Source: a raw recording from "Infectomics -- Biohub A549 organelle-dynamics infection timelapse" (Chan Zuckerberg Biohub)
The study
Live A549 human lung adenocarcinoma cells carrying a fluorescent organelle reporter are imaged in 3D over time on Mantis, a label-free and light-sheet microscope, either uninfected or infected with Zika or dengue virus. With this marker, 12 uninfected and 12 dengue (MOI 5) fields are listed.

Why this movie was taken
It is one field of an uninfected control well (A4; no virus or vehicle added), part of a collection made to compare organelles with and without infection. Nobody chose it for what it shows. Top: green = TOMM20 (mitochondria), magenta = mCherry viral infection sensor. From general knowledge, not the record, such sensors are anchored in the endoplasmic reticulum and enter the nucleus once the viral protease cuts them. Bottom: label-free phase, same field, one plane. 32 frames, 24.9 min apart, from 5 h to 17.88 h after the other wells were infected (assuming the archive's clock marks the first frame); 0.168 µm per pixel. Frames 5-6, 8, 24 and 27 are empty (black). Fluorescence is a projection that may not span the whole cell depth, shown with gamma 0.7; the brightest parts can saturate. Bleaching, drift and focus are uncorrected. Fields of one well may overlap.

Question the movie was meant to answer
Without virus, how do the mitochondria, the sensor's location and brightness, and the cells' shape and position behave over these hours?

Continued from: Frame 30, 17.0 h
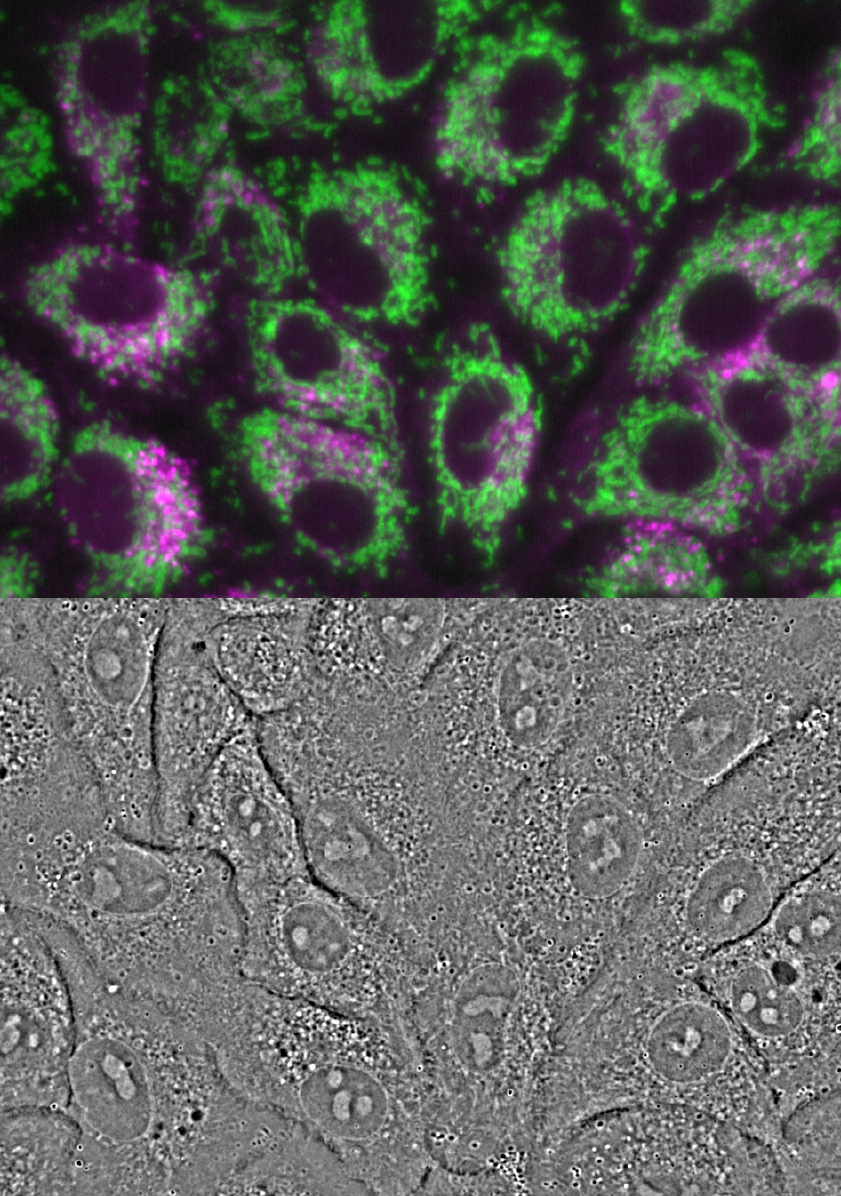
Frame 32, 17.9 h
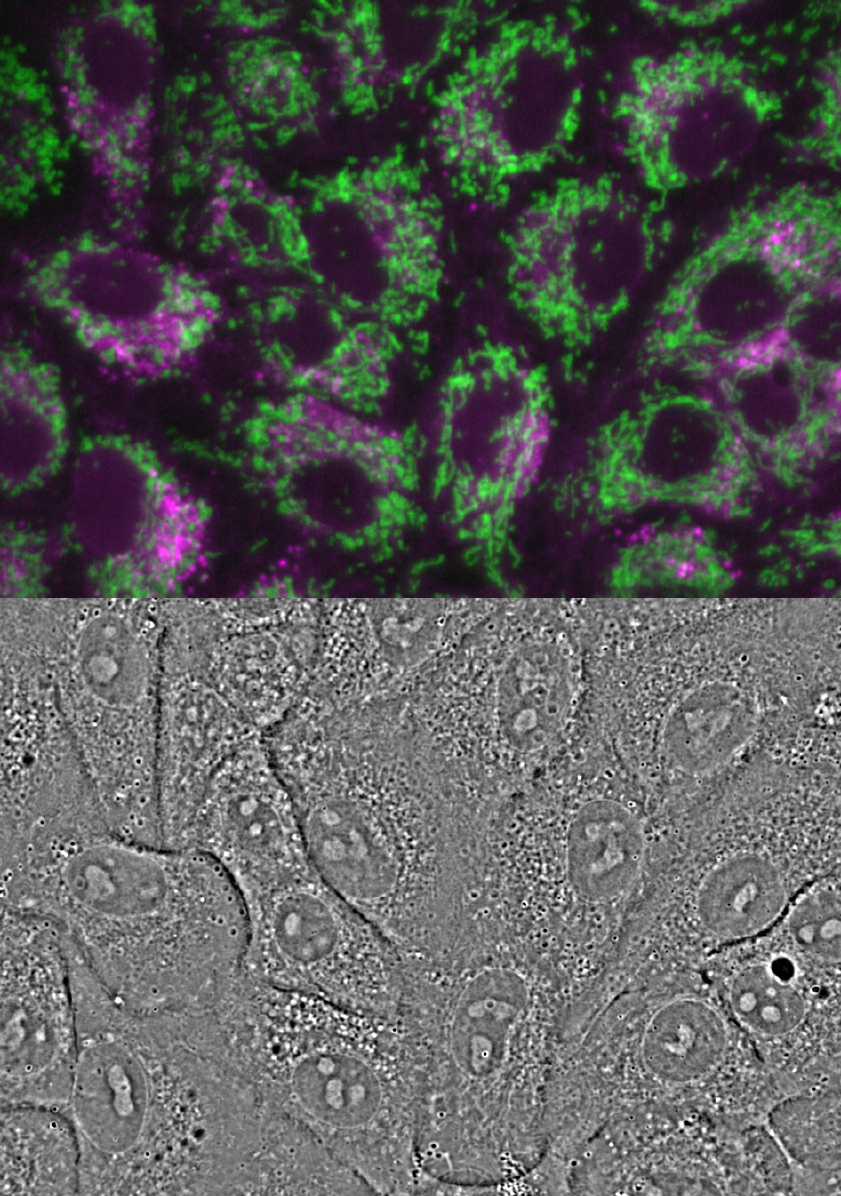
The newest daughters continue to settle back into the sheet. The compact one flattens and loses its thick rim, and its mitochondria resolve into a swirl around central sensor puncta. Neither daughter shows a clearly cleared nuclear area with large nucleoli, so nuclear rebuilding still looks incomplete, although thickness could hide it. Their narrow neighbour keeps its nucleoli and a thick border on one side. Its mitochondria ring the nucleus, as they did at 15.0 h, so this cell did not enter mitosis, and the ring says more about focus than about recovery from the division beside it.

In the lower middle of the field, a cell broadens its rounded leading edge and sends long mitochondrial tubules toward it, probably along microtubules, so local movement continues without open space.

Elsewhere the collars look looser, with isolated mitochondria over many nuclei. Because this happens almost everywhere at once, a shift in focus is likelier than fragmentation.

The sensor stays juxtanuclear and nuclei remain dim. Across these hours, division, migration and gap closure reshaped uninfected cells and their mitochondria without visibly producing strong nuclear sensor.

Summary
A549 cells build a cohesive sheet by crawling, adhering and dividing, and their organelles are rearranged along the way. At 5.0 h the island borders open substrate. Three cells divide, with paired daughters visible by 5.8, 9.6 and 16.6 h. Each mother rounds and spreads its mitochondria through its body, and both daughters inherit mitochondria and sensor. The earlier daughters flatten and rebuild clear nuclei, but the last pair has no distinct nuclei by 17.9 h.

Between 10.8 and 13.7 h a sensor-rich cell crosses the bay, ruffled lamella first and nucleus following, probably by actin-driven protrusion and rear contraction. From 13.7 to 16.6 h neighbouring lamellae, including that of a daughter from the second division, seal the remaining pockets, leaving cell borders.

TOMM20 shows dense perinuclear collars throughout, with filaments reaching into extensions. Collars loosen and swirl, but the field-wide loosening late on probably reflects focus. The sensor stays in juxtanuclear puncta and nuclei remain dim, as expected without viral protease.

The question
Partly answered. Sensor location is the clearest result: at 5.0, 9.2, 12.5, 15.4 and 17.9 h it forms juxtanuclear puncta over a dim nuclear haze, with no strong nuclear accumulation during migration or after division. The haze does not rise over these hours, whereas many nuclei in one dengue field of the same dataset are several times brighter from the first frame. Sensor brightness varies between cells, but bleaching, saturation and focus prevent a reliable time trend for the puncta. Shape and position are well answered: cells round and divide (5.4–5.8, 9.2–9.6 and 16.2–16.6 h), migrate (10.8–13.7 h) and close gaps (13.7–16.6 h). Mitochondria change with cell shape, but projection and focus leave fusion, fission and fragmentation unresolved. This one field cannot show what infection does to mitochondria, and empty frames hide some moments.

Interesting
1. The migrating cell's sensor puncta lie ahead of its nucleus at 12.5 h but beside it by 15.4 h, after contact with the far shore. Polarity may turn with contact. The shift is clear, its cause uncertain. Golgi, lysosome and centrosome markers, with migration on patterned substrates, would test this.

2. In the first and third divisions, one daughter spreads sooner than its sister. Unequal adhesion or neighbour contact could explain it; with two cases, I am moderately sure it occurs and unsure why. Track many divisions with actin and adhesion reporters, and compare isolated with crowded cells.

3. At the right side of the island, two nuclei stay side by side from 5.0 to 17.9 h without a clear border between them, with sensor gathered there from the start. Round, apparently low-density bodies appear beside one nucleus from 8.3 h, reach about 4 µm by 11.2 h and exclude fluorescence; one notches that nucleus at 17.9 h. This may be a binucleate cell with vacuoles; confidence is low. Membrane, DNA and endolysosomal labels in 3D would decide.

